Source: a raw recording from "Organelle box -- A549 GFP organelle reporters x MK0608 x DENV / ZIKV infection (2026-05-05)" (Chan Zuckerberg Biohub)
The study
Live A549 human lung adenocarcinoma cells carry one GFP organelle marker and one mCherry virus reporter. Wells combine dengue, Zika or no virus with the antiviral MK-0608 (blocks viral genome replication) or its solvent DMSO.

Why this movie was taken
It is one of 16 fields of well E2, uninfected with DMSO, a control for the Zika-infected and MK-0608 wells with this marker; it was not chosen for any event. Top left: GFP-SEC61B (endoplasmic reticulum). Top right: label-free phase, one plane. Bottom left: mCherry pAL17, a Zika translocation sensor; from general knowledge, not the record, such sensors are anchored in the endoplasmic reticulum and enter the nucleus when cut by the viral protease. Bottom right: merge, GFP green, mCherry magenta. Spinning-disk confocal; GFP is a maximum projection that may not span the cells' depth. Fluorescence is reduced in size, gamma 0.7, fixed contrast; bright parts can saturate. No bleaching, drift or focus correction. 0.353 µm per pixel. Four frames, at 0, 6, 12 and 18 h after the first; cells can move, divide or detach unseen between them. Fields of one well may overlap.

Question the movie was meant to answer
Without virus or antiviral, how do the cells, the endoplasmic reticulum marker and the Zika reporter look, and does anything change over 18 h?

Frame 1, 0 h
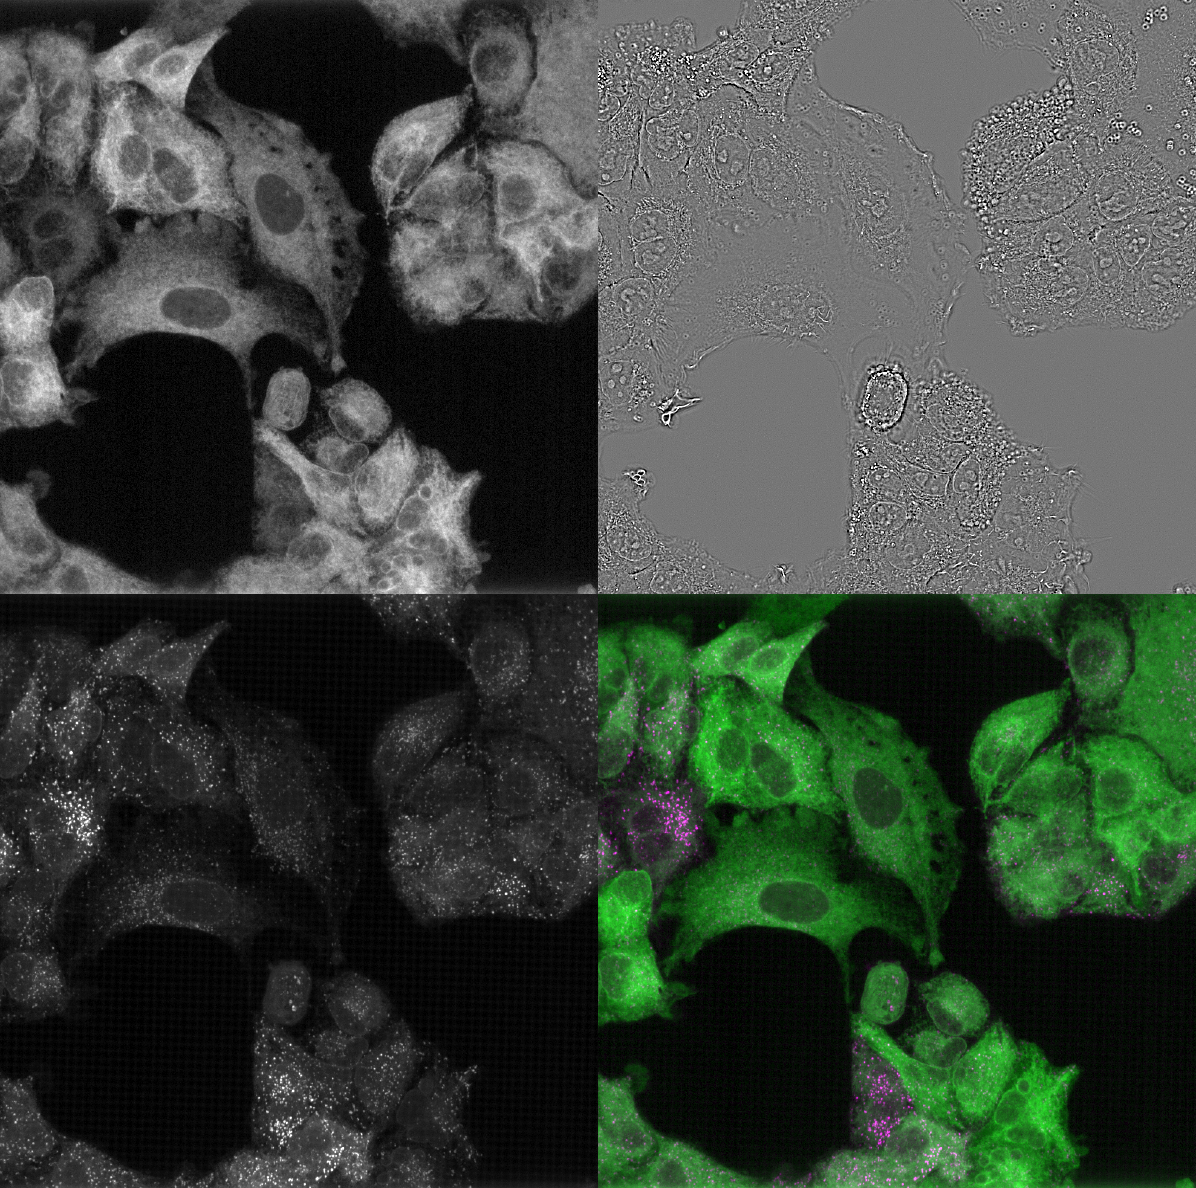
These A549 lung cancer cells carry two reporters. GFP-SEC61B, a subunit of the channel that passes new proteins into the endoplasmic reticulum (ER), marks the ER and the nuclear envelope continuous with it. The pAL17 sensor should stay tethered to the ER until a Zika protease cuts it and its mCherry enters the nucleus. Zika replicates on remodelled ER membranes, so this uninfected, DMSO-treated field sets the baseline for both markers.

The cells form epithelial patches separated by bare substrate. Their ER fills the cytoplasm, thinning toward the edges of two very large, flat cells and rimming dark nuclei. SEC61B level varies between neighbours, probably reflecting uneven transgene expression as well as cell thickness. Several patch-edge cells are still blebbing in phase, most densely one facing the upper gap, yet their ER is intact; blebs accompany cell spreading and cytokinesis as well as apoptosis (PMC6391022). One small, rounded cell may be entering mitosis or poorly attached. In the lower patch, a cell contains several ER-rimmed round compartments, perhaps vacuoles or nuclear lobes and fragments.

No nucleus clearly stands out with mCherry, as expected without protease. The sensor forms a dim haze that faintly rims some nuclei, consistent with ER tethering, plus cytoplasmic puncta, densest in a few cells, including two with weak SEC61B. The puncta are probably sensor delivered to lysosomes, whose proteases mCherry resists (PMC10085801), though aggregates are possible.

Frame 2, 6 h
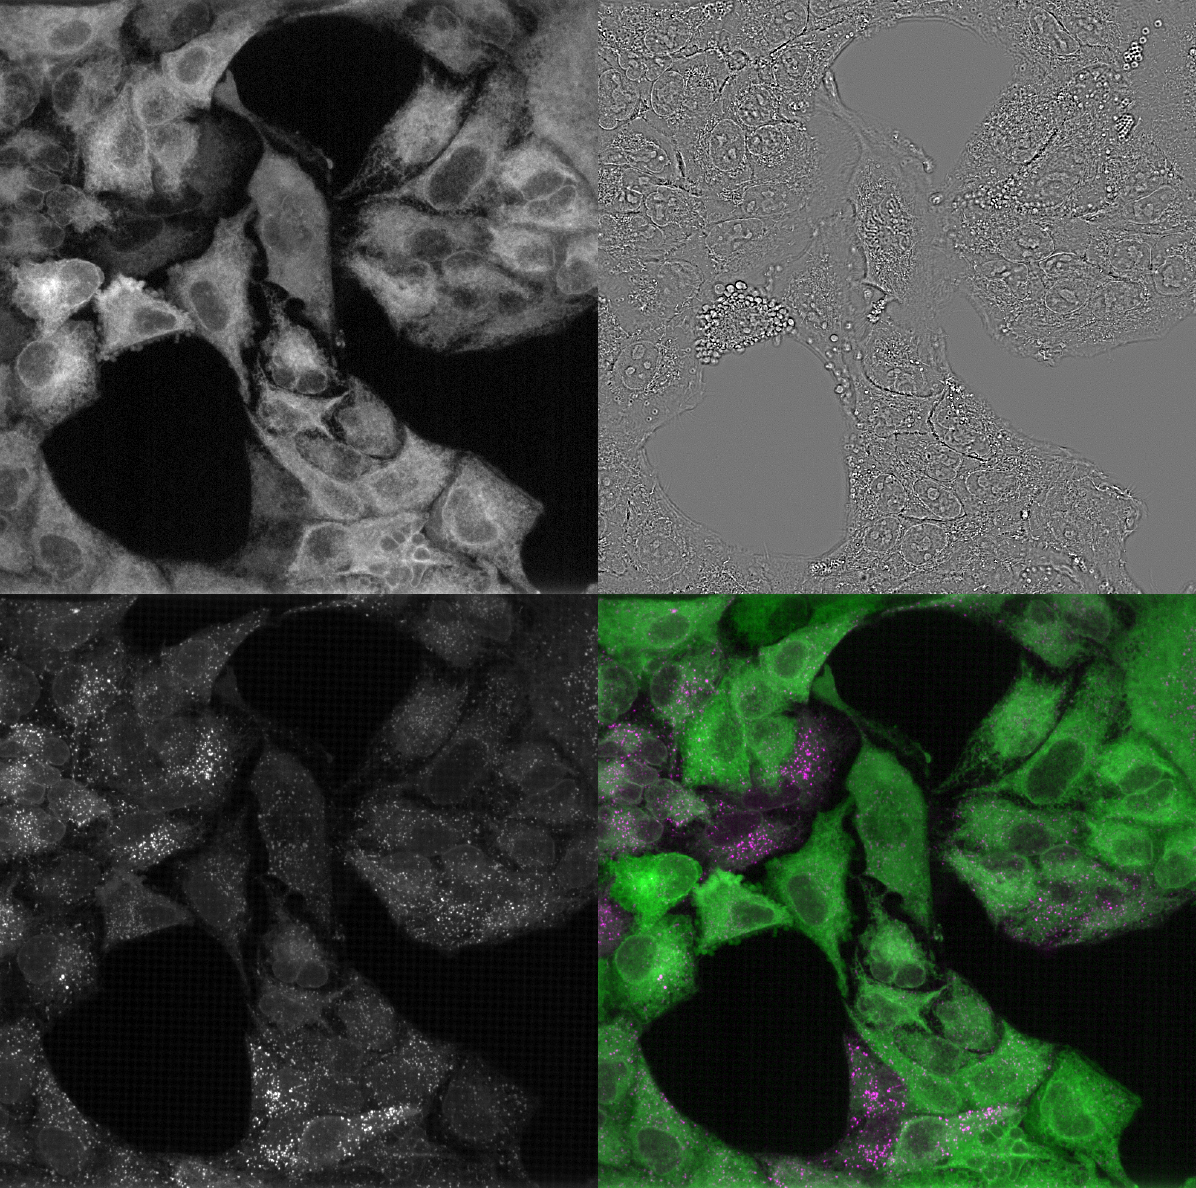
The cells are rearranging rather than deteriorating: patch edges advance and the bare substrate falls from about 31% to 24% of the field. The continuous upper and right-hand bare area is now divided, because thin lamellae of the upper and right-hand patches meet across it. The two very flat cells have probably pulled in. Their likeliest successors are narrower, and SEC61B now veils one nucleus, as expected where a thicker cell stacks ER above and below it. Actomyosin contraction could drive this, although unseen divisions or replacement remain possible.

Where the blebbing cell faced the upper gap, a cell now spreads a lacy ER fringe and keeps few blebs; if it is the same cell, its blebbing was reversible. Beside the left gap, another contracted cell is covered in blebs with an intact nucleus and ER, so blebbing there does not by itself predict death.

The small rounded cell is gone. A spread cell with two small nuclei or nuclear lobes lies nearby, but no track shows that it divided or re-attached. The ER-rimmed compartments in the lower patch persist, probably in the same cell, which makes acute nuclear fragmentation less likely.

More weak-SEC61B, puncta-rich cells appear at left, through migration or division. Sensor mCherry still shows no clear nuclear accumulation, consistent with uncut sensor.

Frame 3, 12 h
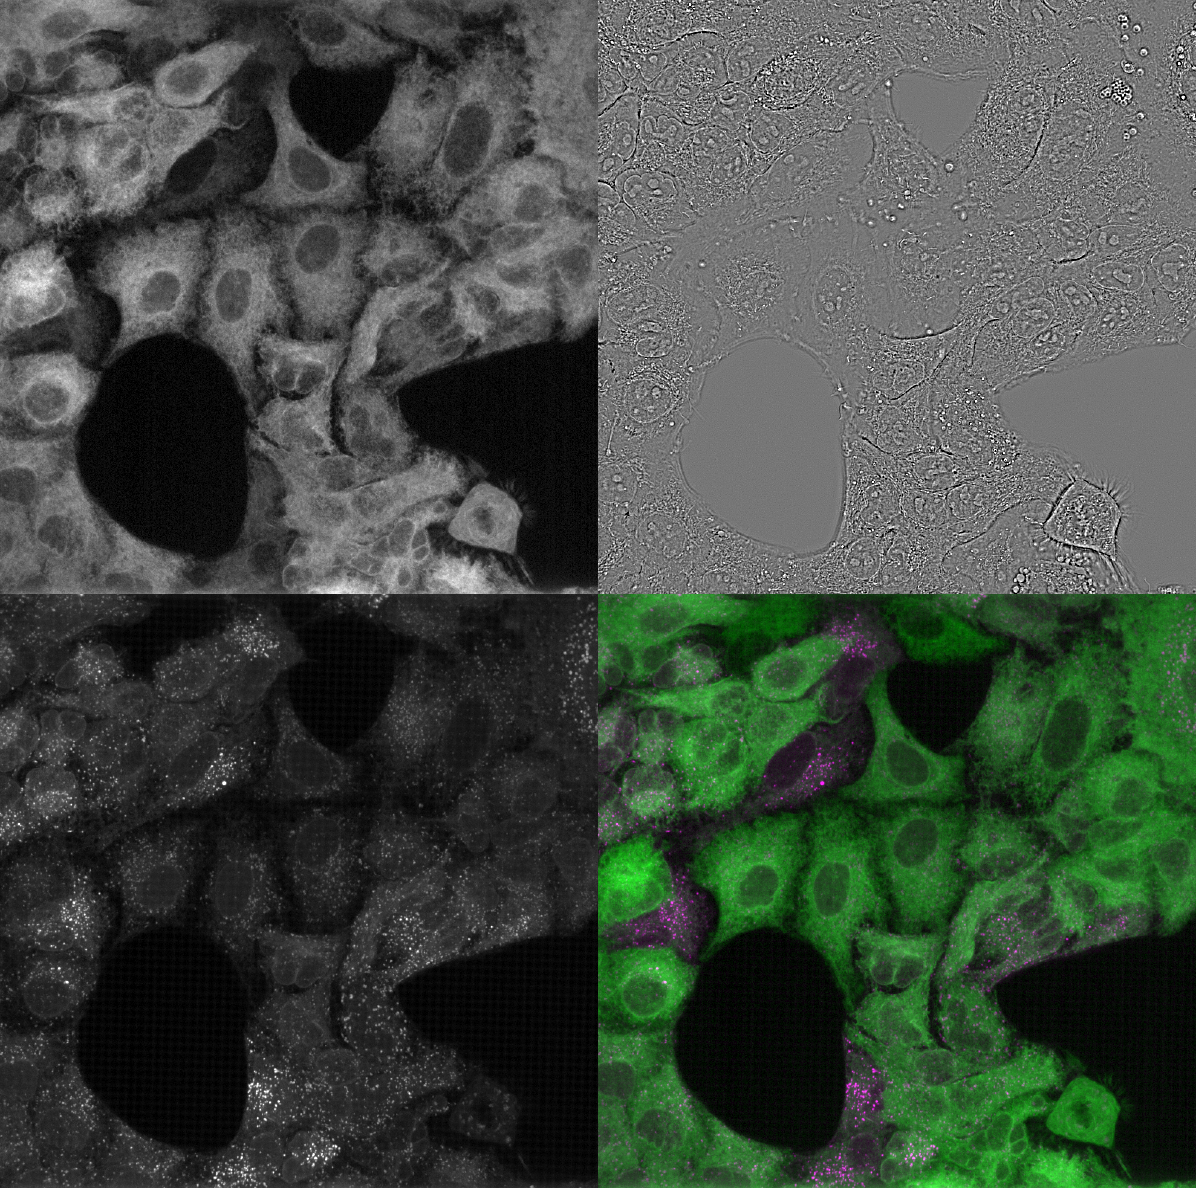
The patches have joined into a nearly continuous sheet. Cell bodies now fill the narrow lamellar bridge between the upper and right-hand gaps. The upper gap shrinks by about two thirds, to roughly 700 µm², while the left one narrows by only about a sixth. Above the left gap, three broadly spread cells show crisp nuclei. Their ER ends in ragged fringes, and phase shows thin cytoplasm beyond it, so the dark bands between them are probably ER-poor lamellae. The veiled nucleus and blebbing cell are gone; if these are the same cells, both had contracted reversibly, though replacement is possible.

At the right-hand gap, a cell, probably the spread one seen there before, has pulled in, leaving retraction fibres. Both SEC61B and the sensor surround a small, irregular central dark area instead of the earlier curved, ER-rimmed nucleus. This suggests mitotic rounding, with ER cleared from the chromosome area, but simple contraction remains possible without a DNA marker.

The two-lobed or binucleate cell probably persists, and ER-rimmed compartments remain in the lower patch. Sensor mCherry stays punctate, without clear nuclear accumulation.

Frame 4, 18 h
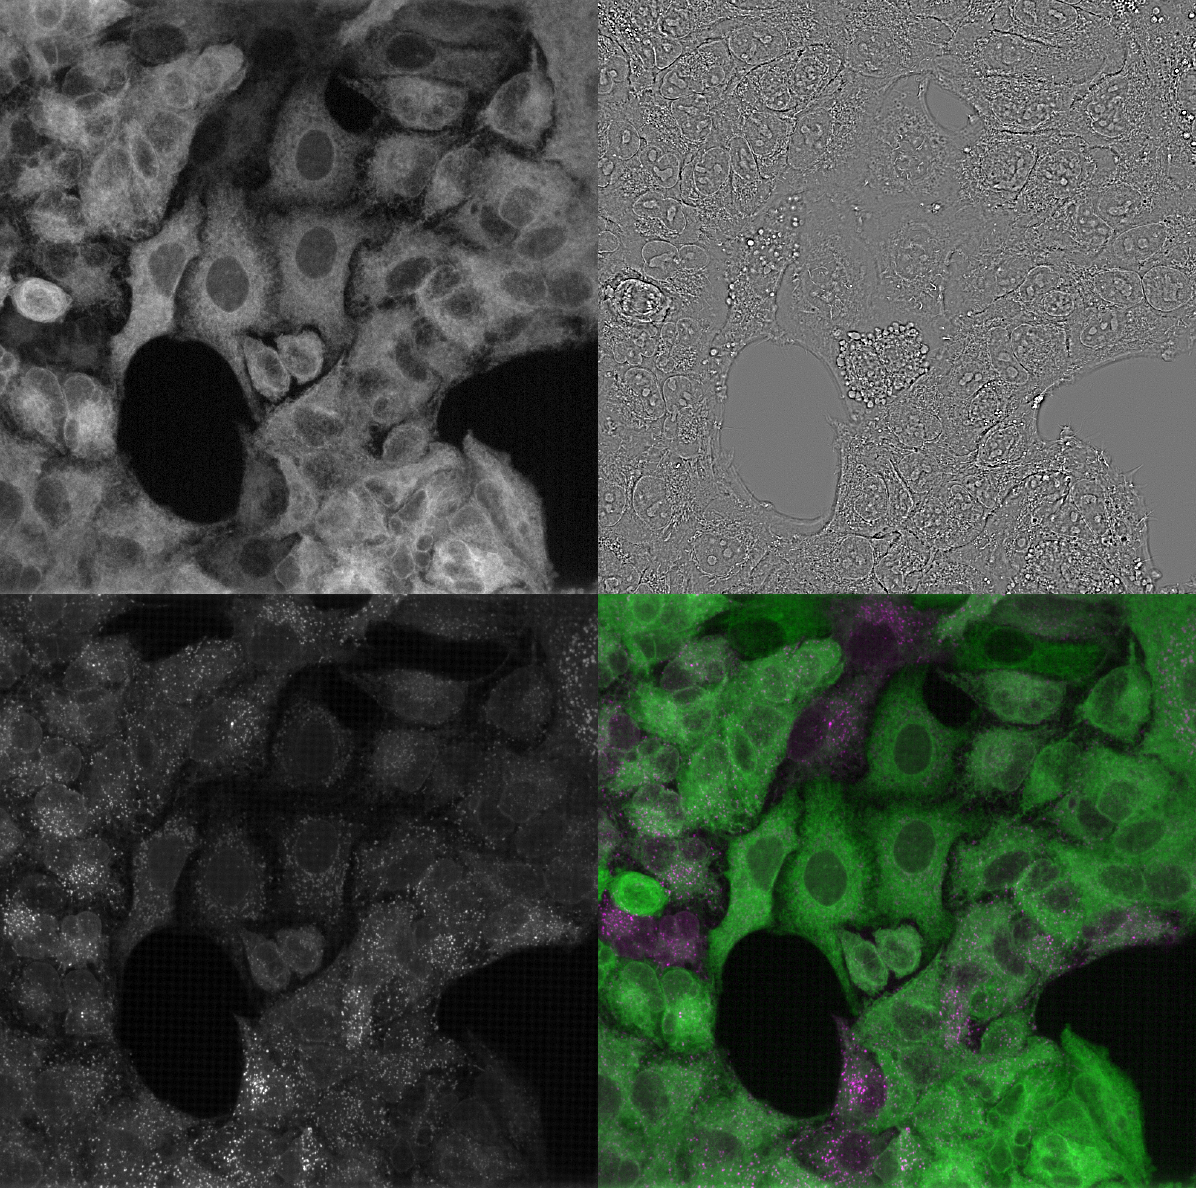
The sheet keeps closing its gaps, leaving about 10% of the field bare, while individual cells change shape. The upper gap is down to a sliver as the cell below it spreads. Cells encroach on the left gap mainly from its outer and lower margins, while the margin facing the right-hand gap barely moves. Spread cells occupy the lower margin of the right-hand gap. The contracted cell there is gone, so its suspected mitosis stays unproven.

Where the two-lobed cell sat, two compact bodies now lie side by side, each with an ER-rimmed nucleus, under dense blebs. They may be its daughters blebbing after late division, or cells beginning apoptosis; their intact ER does not decide it. Farther left, two mirror-image cells with nuclei facing each other replace a single-nucleus cell, suggesting division, and a SEC61B-bright cell has rounded up. One of the three broad cells has narrowed and carries scattered blebs.

The ER-rimmed compartments persist, and phase shows a nucleolus-like body in at least one, favouring a multilobed or fragmented but stable nucleus over vacuoles. Sensor mCherry remains punctate, with faint haze over the compact pair probably reflecting thickness. Uninfected cells thus round, bleb and rearrange without clear nuclear sensor accumulation.

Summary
These uninfected A549 cells spread, crowd and close bare substrate while keeping a continuous ER. GFP-SEC61B marks the ER and nuclear envelope. The pAL17 sensor should stay ER-tethered unless a Zika protease cuts it and frees its mCherry to enter the nucleus. At 0 h the cells form patches with wide gaps, two of them bordered by very large, flat cells, and several edge cells are blebbing. By 6 h thin lamellae link the upper and right-hand patches, the flat cells have probably contracted, the most densely blebbing site holds a spread cell, and another cell beside the left gap is blebbing. By 12 h the patches form a nearly continuous sheet, three broad cells sit above the left gap, and a contracted, possibly mitotic cell trails retraction fibres. By 18 h the upper gap is a sliver and the other gaps are smaller, while two compact bodies lie under dense blebs. Bare substrate falls from about 31% to 24%, 17% and 10% of the field. Migration, spreading and probably division fill the gaps, but no division is caught and identities across 6 h steps are uncertain. Sensor mCherry stays mainly punctate with dim haze throughout.

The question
Largely answered for this field. All four frames show ER filling the cytoplasm around dark nuclei and sensor mCherry in cytoplasmic puncta, with no clear nuclear accumulation, as expected without protease. In most nuclei sampled, sensor haze is about 0.6–1.1 times that in the surrounding cytoplasm; the compact, thick cells at 18 h reach about 1.5 against thin neighbours. By comparison, two Zika-infected fields at the same contrast show many smoothly filled nuclei from 6 h onward, several about four to six times brighter than their surroundings at 18 h, so the sensor can respond and its silence here is informative. What changes is mainly the cells: gaps close from 0 to 18 h, and individual cells round, bleb or contract at every time point. Blebbing is also common in a sibling uninfected field. Such changes therefore cannot by themselves be read as Zika effects. SEC61B and sensor levels differ between cells at every time. Small brightness trends are unreliable without bleaching or focus correction. With no untreated wells and few fields, a DMSO effect cannot be isolated, nor a false-positive rate set.

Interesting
1. Some SEC61B-poor cells carry dense sensor puncta in every frame. This is not a general inverse relation: across the field, small regions with more SEC61B tend to have more sensor puncta signal at every time (rank correlation 0.2–0.5), although cell thickness may drive that. Separate transgene silencing or differing lysosomal load could explain the exceptions. Test: per-cell quantification of both markers, with LAMP1 or LysoTracker staining.

2. ER-rimmed round compartments persist in the lower patch from 0 to 18 h, probably in the same cell or its descendants. A nucleolus-like body in at least one, and lobed nuclei elsewhere in the field, favour lobes or fragments of an abnormal nucleus over vacuoles. Persistence is fairly secure; identity is not. Test: a DNA dye, lamin staining and z-stacks.

3. Blebbing cells keep intact ER at 0, 6 and 18 h, and spread cells occupy the sites of the densest 0 h blebbing cell and the 6 h one a frame later. Reversible blebbing during spreading is the likeliest reading for these, though replacement is possible. The 18 h pair could be daughters of the two-lobed cell or dying; confidence in either fate is low. Test: imaging every 5–10 min with a DNA marker and a caspase reporter.

